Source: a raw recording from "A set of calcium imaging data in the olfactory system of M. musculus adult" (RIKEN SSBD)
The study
In vivo two-photon GCaMP imaging at several stages of the adult mouse olfactory system, comparing activity during nasal airflow (natural breathing, artificial sniffing or continuous flow) and during odors at several dilutions.

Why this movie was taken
It is one trial of a concentration series that includes butyric acid, 'Hex' and blank trials. The mouse is alive and tracheotomized, with artificial sniffing, one cycle per 0.6 s (inferred). Mitral/tufted cells, probably their dendrites in glomeruli (inferred), express the calcium indicator GCaMP3. The odor is 'Hex' (hexanoic acid or hexanal, unclear which) at 1:100, read from the file label. Both panels show the same 509 x 24 µm strip. Top: fluorescence, gray. Bottom: dF/F against the mean of 48-53 s; black no change, red +30%, yellow +80%, white +150% or more, blue -25%, cyan -50%. There are 207 frames, 0.106 s apart, each the mean of 3 scans, covering 48.0-69.8 s of a 73 s recording. Stimulus and sniff times are not recorded; odor onset near 55 s is inferred from sampled trials of the series. The dF/F is blurred by 4 µm; motion and bleaching are uncorrected.

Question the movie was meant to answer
Does fluorescence change along the strip around the inferred odor time, and if so where, when and in which direction?

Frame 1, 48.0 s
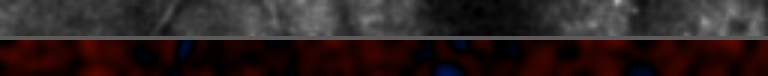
The strip probably crosses several glomeruli, where mitral and tufted cells spread their dendritic tufts to receive glutamate from olfactory sensory axons. In mice, each glomerulus generally pools axons from neurons sharing one odorant receptor, so an odor is encoded by which glomeruli respond and how strongly. Depolarization opens dendritic calcium channels and NMDA receptors; GCaMP3 binds the incoming calcium, brightens within about 0.1 s and fades over a few hundred milliseconds (about 45 ms rise and 245 ms decay in beating heart cells, PMC4630588), fast enough to show single sniffs. Local inhibitory interneurons can lower this activity. Artificial sniffing draws air through the nose every 0.6 s or so, and because many sensory neurons also respond to airflow pressure, the cells may carry a sniff rhythm even without odor. The trial asks what 'Hex' at 1:100 adds to it.

For now the mitral/tufted cells are in their pre-odor state. GCaMP3 neuropil forms mottled patches, interrupted by a wide dim stretch that is perhaps a vessel shadow or a sparsely labelled gap. Most of the strip sits slightly above its 48–53 s mean, with a few small dips mainly where labelling is dim, and no single patch stands out. This weak, widespread elevation could be a sniff-phase rise, early bleaching or noise; one frame cannot separate them.

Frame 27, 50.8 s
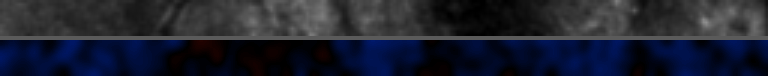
The mitral/tufted cells are still in their pre-odor state, but they already pulse with the sniff. GCaMP3 rises and falls by about 5–10% every 0.6 s in nearly every labelled patch, matching the artificial sniffing cycle. The far-end patch peaks about 0.1 s before the others, while the patch beyond the oblique line hardly follows the rhythm. Around 49.8 s the two labelled patches beyond the dim stretch are both near a peak; by 50.8 s nearly the whole strip is in a trough.

Airflow-driven sensory input is the likely source: olfactory sensory neurons are mechanosensitive (PMC8007577), and a blank trial from this series shows the same rhythm and the same far-end lead. Glomeruli differing in airflow sensitivity or sniff phase would then pulse with different strength and timing. Sideways tissue movement at this rhythm is below about 0.1 µm and the fine texture keeps its outlines, so movement is at most a minor contributor, although small focal shifts are not measured directly. The repeated return to the same level makes bleaching a poor explanation. These pulses set the background that an odor response must exceed.

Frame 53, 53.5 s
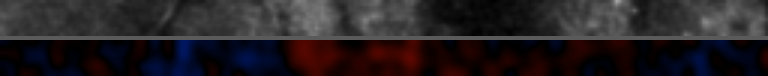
The mitral/tufted cells remain in their pre-odor state, and the swings that differ from patch to patch are the same 0.6 s sniff pulse arriving at different times. At 51.7 s the labelled neuropil before the wide dim stretch is at its peak, while the far-end patch, which peaked about 0.1 s earlier, has already fallen back. At 52.1 s the far-end patch is up first and its neighbour follows 0.1 s later. Most of the strip is in a trough at 52.6 s, the far-end patch is lowest at 53.1 s, and at 53.5 s the two bright patches before the dim stretch are again raised.

Changes in laser power or bleaching should affect all patches alike, so they cannot explain this staggered pattern. Glomeruli driven at different sniff phases explain it well: in anesthetized mice, sniff-locked glomeruli and tufted cells each keep their own preferred phase (PMC7378796). The outlines stay fixed, which argues against sideways movement, though small, uneven focal shifts could add a little. Each rise stays near 10% and lasts only part of a cycle, so none is yet a sustained response.

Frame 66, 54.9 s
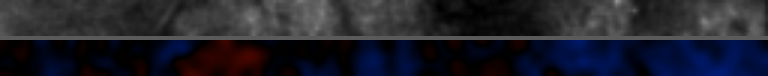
One patch of mitral/tufted neuropil may be starting to depolarize more than its neighbours. At 54.7 s GCaMP3 brightens in the patch beside the oblique line, by about 11% on average, while much of the strip rises weakly; by 54.9 s the two far patches have dropped below baseline but this patch stays slightly raised, though weaker. The raised area is about 60 µm wide and stops at the patch's borders, as expected if tufts in one glomerulus share sensory input. It comes close to the inferred odor onset, so it could be the first 'Hex'-evoked input or one spontaneous rise in a patch that hardly follows the sniff rhythm; two frames cannot decide, and persistence over further sniffs would favor odor.

The other patches keep pulsing. The far-end patch is low at 53.7 s, high at 53.9 s, low at 54.2 s and high again near 54.5 s, one sniff cycle per repeat. GCaMP3 can decay within about a quarter of a second (PMC4630588), so these quick falls fit calcium clearing between sniffs and need no focal movement. The dip of the far patches at 54.9 s is the ordinary trough of this rhythm.

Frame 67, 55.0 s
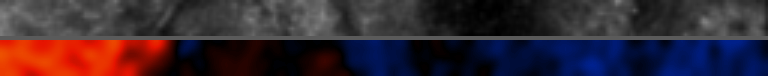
The mitral/tufted cells in the patch at the near end of the strip, on the other side of the oblique line, have depolarized abruptly, the first clear response in this trial. GCaMP3 there goes from baseline to roughly 35% above it in about 0.1 s across some 80 µm, tapering to about 20% toward the oblique line, and the gray image brightens with outlines unchanged. The rise ends near the line, probably a boundary between glomeruli, so the responding tufts likely share sensory axons; the patch spans at least 110 µm, wider than the median mouse glomerulus of about 78 µm (PMC12686850), so more than one glomerulus could take part. Such a fast, near-simultaneous rise suggests a synchronized volley of glutamate from those axons, probably as a sniff carries 'Hex' to the epithelium. It is several times the sniff pulses seen so far, which makes an ordinary sniff or a focal shift unlikely; persistence is untested.

The patch that brightened at 54.7–54.9 s is already fading, so its small rise was probably background. The far patches are low, but a trough of the sniff rhythm is due now, so this need not be lateral inhibition.

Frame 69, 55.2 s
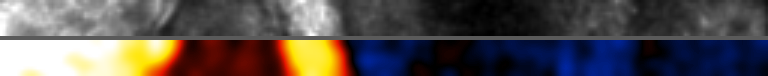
A second, separate group of mitral/tufted tufts has now joined the response, so at least two territories are probably receiving strong sensory input while the tissue between them receives little. GCaMP3 in the near-end patch keeps climbing, to 150% or more above baseline over about half its area, the limit of the display. A band about 40 µm wide, before the wide dim stretch, starts about 0.1 s later and reaches roughly 80–90%, its bright spots intensifying in place.

Both rises fall within a third of a sniff cycle, fitting one odor-laden inhalation. The lag is about as long when 'Hex' is diluted to 1:900 or 1:8100, so slower or later input to the band explains it better than a need for higher concentration. The neuropil between them rises only slightly, perhaps partly from out-of-focus light. Such large, bounded increases make focal shift very unlikely.

The patches on either side of the dim stretch should be at the peak of their sniff pulse now, yet both stay about 7–10% low. A missed pulse that coincides with strong excitation nearby is the first hint that their activity is being suppressed.

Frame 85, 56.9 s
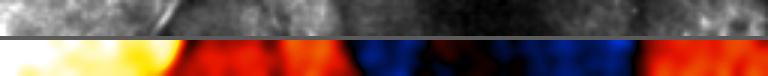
The 'Hex' response now differs between territories: one holds, one fades, a third joins late and a fourth falls silent. In the near-end patch, mitral/tufted tufts keep GCaMP3 at or above about 150% past 56.4 s, over two sniff cycles, then pulse between about 115 and 135%, so odor input continues. The narrow band peaks near 140% at 55.5 and again at 55.9 s, reaches only about 80% with the sniff at 56.6 s and is near 40% by 56.9 s. Adaptation of its sensory neurons, or GABA release from local interneurons, could cut its drive.

The far-end patch rises at 55.8, 56.4 and 56.9 s, with falls between, reaching about 35% in the last two. This spacing is the sniff cycle, so the patch responds sniff by sniff. The neuropil between the two strong responders climbs to about 25%.

The patch just before the dim stretch has lost its sniff pulse and sits flat at about 7% below baseline, and the patch just beyond it swings weakly around about 10% below. Movement or bleaching cannot silence one patch while its neighbours keep pulsing, so these tufts are probably suppressed, by inhibition or by losing glutamate input. In a blank trial the first patch keeps pulsing, so its silence goes with odor; the second dips there too.

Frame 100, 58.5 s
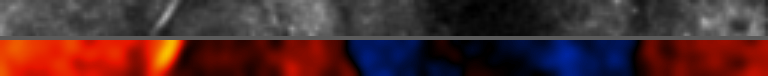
The odor response is now declining in both strong responders, one sniff pulse at a time. In the near-end patch, mitral/tufted GCaMP3 falls from about 135% above baseline to about 35%, re-rising at 57.4 and 58.1 s, one sniff cycle apart; each smaller pulse shows sensory input still arriving. The narrow band fades to about 15–20%. In a trial at 1:8100 the near-end patch holds its response much longer, so this early decline probably reflects adaptation or growing inhibition at high concentration rather than the end of the odor. Stronger adaptation of glutamate input at higher concentration is known in mouse glomeruli (PMC8059884). A sliver beside the oblique line stays at about 60–70%, perhaps tufts with longer-lasting input, or neuropil whose low baseline inflates dF/F.

The far-end patch now pulses to about 50% at 58.2 s and falls to about 17% by 58.5 s, a decay that GCaMP3 can follow. The narrow band rises as it falls, so the two now respond at different sniff phases. The patch just before the dim stretch stays flat about 8% below baseline and the patch beyond it remains low, so their suppression persists.

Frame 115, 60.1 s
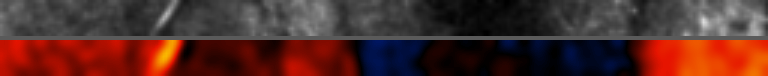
The near-end and far-end territories are now moving apart: near-end mitral/tufted tufts keep winding down while the far-end patch holds. Near-end sniff pulses shrink from about 55% to about 35% above baseline, with low points falling from about 35% to 17%; far-end pulses keep peaking near 50% with low points near 20%. Slow or facilitating sensory input could sustain the far end, as could release from inhibition. A blank trial also shows a smaller far-end rise at this time, so part of it is probably not caused by odor.

The two end patches brighten together at 58.7, 59.3 and 59.9 s while the narrow band peaks about half a sniff cycle later. Before the odor the band pulsed with the near end, so the odor has probably shifted when its input arrives or how it is inhibited within each sniff. The far-end texture brightens and dims as a whole without changing its pattern, which fits calcium better than focal movement.

The persistent sliver overlies the oblique line rather than sitting beside it, so it may be a labelled process with lasting calcium or one displaced in focus. The patch before the dim stretch stays flat about 8% low; its suppression has not lifted.

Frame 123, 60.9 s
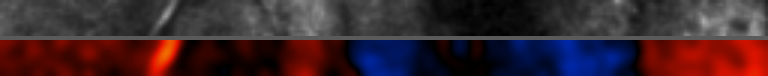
The near-end mitral/tufted tufts keep approaching rest, still with one pulse per sniff. Near-end GCaMP3 dips from about 20% above baseline to 13%, regains about 25% by 60.4–60.5 s, then falls to about 10%, below its earlier low points, as calcium is cleared. The far-end patch pulses in step, reaching about 54% at 60.6 s, and its low points stay near 20–22%, so it holds while the near end fades.

The narrow band again peaks as both ends fall, half a cycle out of step. The far end loses about 30 points in roughly 0.2 s, which GCaMP3 decay of about a quarter of a second can produce (PMC4630588). Sniff-timed input therefore explains these swings without focal movement, though a small contribution from the tracheotomized mouse's own breathing is not excluded.

The patch just before the dim stretch stays about 8% below baseline without its pre-odor pulse, and the patch just beyond it swings weakly between about –2 and –12%. This unchanged level argues against progressive bleaching and fits lasting suppression.

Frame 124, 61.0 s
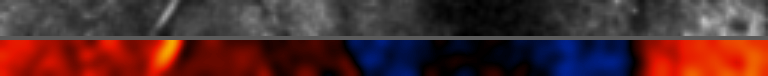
The two end territories brighten together again: the next sniff pulse rides on top of the fading odor response. Within about 0.1 s, GCaMP3 rises from about 10% to 23% above baseline in the near-end mitral/tufted tufts and from about 22% to 39% in the far-end patch, while the narrow band drops from about 13% to 7%.

The last shared peak was at 60.5–60.6 s, one sniff cycle ago. Sniff-timed sensory input explains so regular and fast a rise, and the opposite change in the band reflects its later phase within the sniff. The patches flanking the dim stretch stay about 7–10% low as the ends rise, without a pulse of their own above baseline, so their suppression continues.

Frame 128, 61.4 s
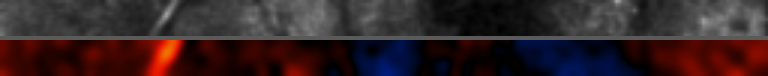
The responding mitral/tufted territories keep returning toward rest, and the far-end patch now joins the decline. After the sniff pulse peaks near 61.1 s, near-end GCaMP3 falls from about 23% above baseline to 7%. The far-end patch drops from about 45% to 12%, clearly below its previous low points near 20%, so its sustained drive is probably ending.

The patch just beyond the dim stretch rises from about –10% to slightly above baseline at 61.2–61.3 s, its first pulse to clear baseline since the response began, then sinks to about –4%. The patch just before the dim stretch moves up only a little, from about –9 to –4%. It looks as if suppression is starting to lift as the responders fade. Such quick recovery argues against bleaching as the cause of the dip.

The narrow band and the patch beyond the dim stretch peak 0.1–0.2 s after the ends. Glomeruli receiving input at different sniff phases could produce this lag.

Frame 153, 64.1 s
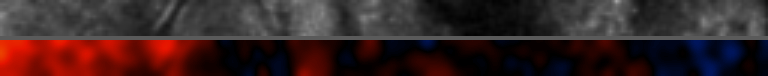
Activity now reverses between territories. The two 'Hex'-responsive territories sink slightly below rest: near-end mitral/tufted GCaMP3 stays at about –4% from 62.2 to 63.3 s and almost loses its sniff pulse, while the narrow band dips to about –10%. The patches flanking the dim stretch do the opposite. They overshoot to about 13–18% above baseline, with sniff pulses fully back at 61.9, 62.4 and 63.0 s. This rebound probably marks release from suppression as the odor ends. It does not occur in a blank trial but recurs at 1:900 and 1:8100. The silenced responders may have adapted sensory neurons that no longer follow airflow, or may now be inhibited themselves.

From 63.6 s the near end pulses again, to about 13%, falls back, then reaches about 22% at 64.1 s, while the band recovers to about 9%. Both earlier responders are involved, so this may be renewed sensory drive, but with so little seen it is not yet a second response.

The oblique line changes from one streak to a doubled one and its excess signal shrinks, so slow displacement explains that sliver better than lasting calcium. The far-end patch drifts to about –8%, ending its rise.

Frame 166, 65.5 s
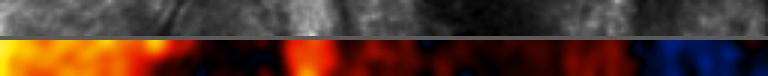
The two 'Hex'-responsive territories are now mounting a second response. Mitral/tufted GCaMP3 in the near-end patch grows with each sniff, peaking at about 34% above baseline at 64.2 s, 47% at 64.8 s and 60% at 65.5 s, and the narrow band climbs from about 24 to 34 to 40%. The neuropil between them stays near baseline, so the same glomeruli are probably being driven again.

This response builds over more than a second, whereas the first neared its peak within a few tenths. Input that strengthens from sniff to sniff, as odor returns gradually or sensory neurons recover while it clears, could explain this; the movie cannot say which. The near end shows no such second rise in a blank trial or at 1:900 and 1:8100, so it seems to need a strong stimulus.

The peaks are one sniff cycle apart, and each falls within about 0.3 s as calcium clears. The patches flanking the dim stretch pulse in step but only to about 8–13%, close to their resting rhythm. The far-end patch averages about 6% low without deepening as the responders rise, giving no sign of new lateral inhibition there.

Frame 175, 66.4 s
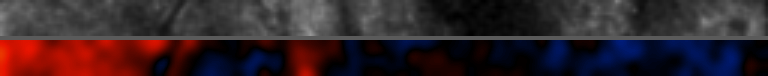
The second response has probably stopped growing: the mitral/tufted tufts in both responding territories now pulse around a level instead of climbing. Near-end GCaMP3 falls from about 60% above baseline to 22% at 65.8 s, returns to about 59% at 66.0 s, then drops to 22% again at 66.4 s. The narrow band follows, with its second peak lower (about 32%) and its last trough near 11%, so its drive may already be waning.

Peaks and troughs each repeat after about 0.6 s, the sniff cycle. Sniff-timed glutamate release explains the rises, and the falls are no faster than GCaMP3 can decay once calcium clears. These pulses are about four times the near end's pre-odor rhythm, so the sniffs now bring extra drive. The non-responding patches dim at the same moments because they share the ordinary sniff rhythm. The band now pulses with the near end, whereas around 60 s it was half a cycle out of step; the return to its pre-odor phase fits input or inhibition that had been shifted during the odor.

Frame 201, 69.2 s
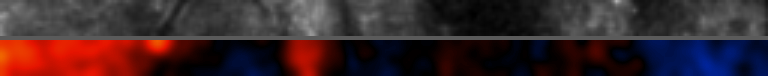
The second response is waning slowly, sniff by sniff. Near-end mitral/tufted GCaMP3 still peaks at about 59% above baseline at 66.6 s, then at about 52, 42, 40 and 38% on the next four sniffs, up to 69.1 s, falling to about 11–22% between them. The narrow band pulses in step, mostly between about 8 and 30%, with one stronger pulse of about 34% at 68.4 s. The repeated rises in the same two territories suggest that their sensory axons still deliver sniff-timed glutamate, though less strongly.

The patches flanking the dim stretch carry only their ordinary small sniff pulses. The far-end patch dips to about –11% at 66.8 s, but it reaches the same level in every cycle. It also falls about 0.1–0.2 s before the near end, as it did before the odor, so the dip is a trough of its rhythm and not evidence of lateral inhibition.

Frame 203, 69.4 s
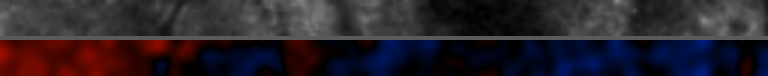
The mitral/tufted tufts in both 'Hex'-responsive territories fall back from their latest sniff pulse. GCaMP3 drops within about 0.2 s from roughly 29% above baseline to 12% in the near-end patch, and from about 18% to 4% in the narrow band. Both land at or a little below the low points of the previous cycles, which fits a waning but unfinished response.

The pause in sensory glutamate release between sniffs lets the dendrites clear calcium, and a fall of this speed is within reach of GCaMP3 decay. The patch just beyond the dim stretch also slips, from about 3% above baseline to 5% below, as its own small sniff pulse ends. The far-end patch, which leads the rhythm, is already turning up from about –10% to –5%, so the dimming is not uniform along the strip and a change in laser power is unlikely. It shows no new inhibition.

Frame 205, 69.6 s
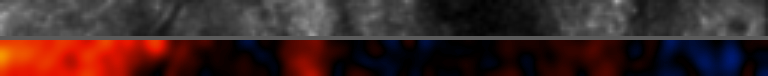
The near-end mitral/tufted tufts brighten with the next sniff, so sensory drive continues on its slowly falling course. GCaMP3 there climbs from about 12% above baseline to 34% within about 0.2 s, slightly below the previous peak of about 38%, with the outer edge highest. The narrow band rises with it, from about 4% to 14%. Another sniff-timed volley of glutamate onto the same two glomeruli fits this.

The patch just beyond the dim stretch gains about 10 points, from –5% to 5%, its ordinary sniff pulse. The near-end gain is about twice as large, and well above its own pre-odor pulse, so extra sensory drive there remains likely. The low neuropil between the responders stays near baseline. The far-end patch stays slightly low without deepening, so no new lateral inhibition is evident.

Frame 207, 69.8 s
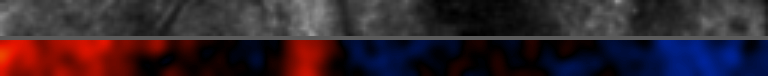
The two 'Hex'-responsive territories are still pulsing as the movie ends, slightly out of step. Near-end mitral/tufted GCaMP3 eases from about 34% above baseline to 21%, while the narrow band is still at its peak, near 18%. The band also lagged at the first onset, so its sensory input may arrive slightly later in each sniff.

The far-end patch darkens to about 10% below baseline and the patches flanking the dim stretch dip to about –3 to –5%. These are the usual troughs of the sniff rhythm, so they do not show lateral inhibition.

Overall, fluorescence rose strongly in two bounded territories near the inferred odor onset, more slowly at the far end, and fell in the patches flanking the dim stretch, one of which lost its sniff pulse until the response ended. These patches then rebounded while the responders dipped, and the two responders rose again more weakly. This supports selective excitation by 'Hex' together with suppression of neighbouring mitral/tufted tufts; whether the suppression is lateral inhibition or lost sensory input, and what causes the second rise, remain unresolved.

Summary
Mitral and tufted cells spread dendritic tufts in glomeruli, where sensory axons release glutamate; depolarization lets calcium in and GCaMP3 brightens. Each glomerulus generally pools axons sharing one odorant receptor, so an odor activates a subset.

From 48.0 to 54.9 s, nearly every labelled patch pulsed by about 5–10% once per 0.6 s sniff, as in a blank trial. At 55.0 s the near-end territory depolarized abruptly, passing 150% above baseline by 55.2 s. A narrow band about 40 µm wide followed roughly 0.1 s later and peaked near 140% at 55.5 and 55.9 s. The band faded first; both declined sniff by sniff. The far-end patch built up from 55.7 s, pulsing to about 50% until 61 s. Meanwhile the patch just before the dim stretch lost its pulse and lay flat about 7% below baseline; the patch just beyond it also sank.

At about 61.5 s this reversed: both suppressed patches rebounded to about 13–18%, while the strong responders dipped 4–10% below baseline until 63.3 s. The responders then rose again, the near end to about 60% and the band to about 40% at 65.5 s, and were waning but still active at 69.8 s. The 0.6 s swings are most simply sniff-timed input; sideways movement at that rhythm is below 0.1 µm.

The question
Answered for where, when and in which direction. Mitral/tufted fluorescence rises near the inferred odor time in two bounded territories, the near end and the narrow band, from 55.0 s; the 55.2 s frame shows this best. The near-end response is absent from a blank trial (at most about 10%) and recurs at 1:900 and 1:8100, so attribution to the odor is well supported. The band reaches about 35% in the blank too, and the far end about 20%, so part of their rise comes from something other than odor, perhaps a change in airflow or residual odor. Fluorescence also decreases: the patch before the dim stretch falls and stops pulsing only in the 'Hex' trials and rebounds afterwards, which indicates suppression. The patch beyond it dips in the blank as well. The near end's weaker second rise (64.1–69.8 s) is absent from the blank and from the weaker 'Hex' dilutions; its cause is not visible. Stimulus times and axial focus were not recorded.

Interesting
1. One patch is silenced while its neighbours are excited, then rebounds. I am confident of the suppression, unsure of its cause: lateral inhibition, or loss of glutamate input, which accompanied nearly all suppressed mitral/tufted responses in another study (PMC8059884). Test: image glutamate and calcium together, and block GABA receptors locally.

2. The same two territories respond twice, with a dip between. Odor clearing or returning, or recovery of sensory neurons, could re-excite them. I am fairly sure of the re-rise, unsure of its cause. Test: record odor concentration with a photoionization detector, vary odor duration, and image sensory axon terminals.

3. The near-end response outlasts this one at 1:900 and 1:8100, so stronger odor gives a shorter response. Sensory adaptation or inhibition that grows with concentration could cut it short; single trials, so moderately sure. Test: repeat each dilution and compare axon-terminal with mitral/tufted signals.

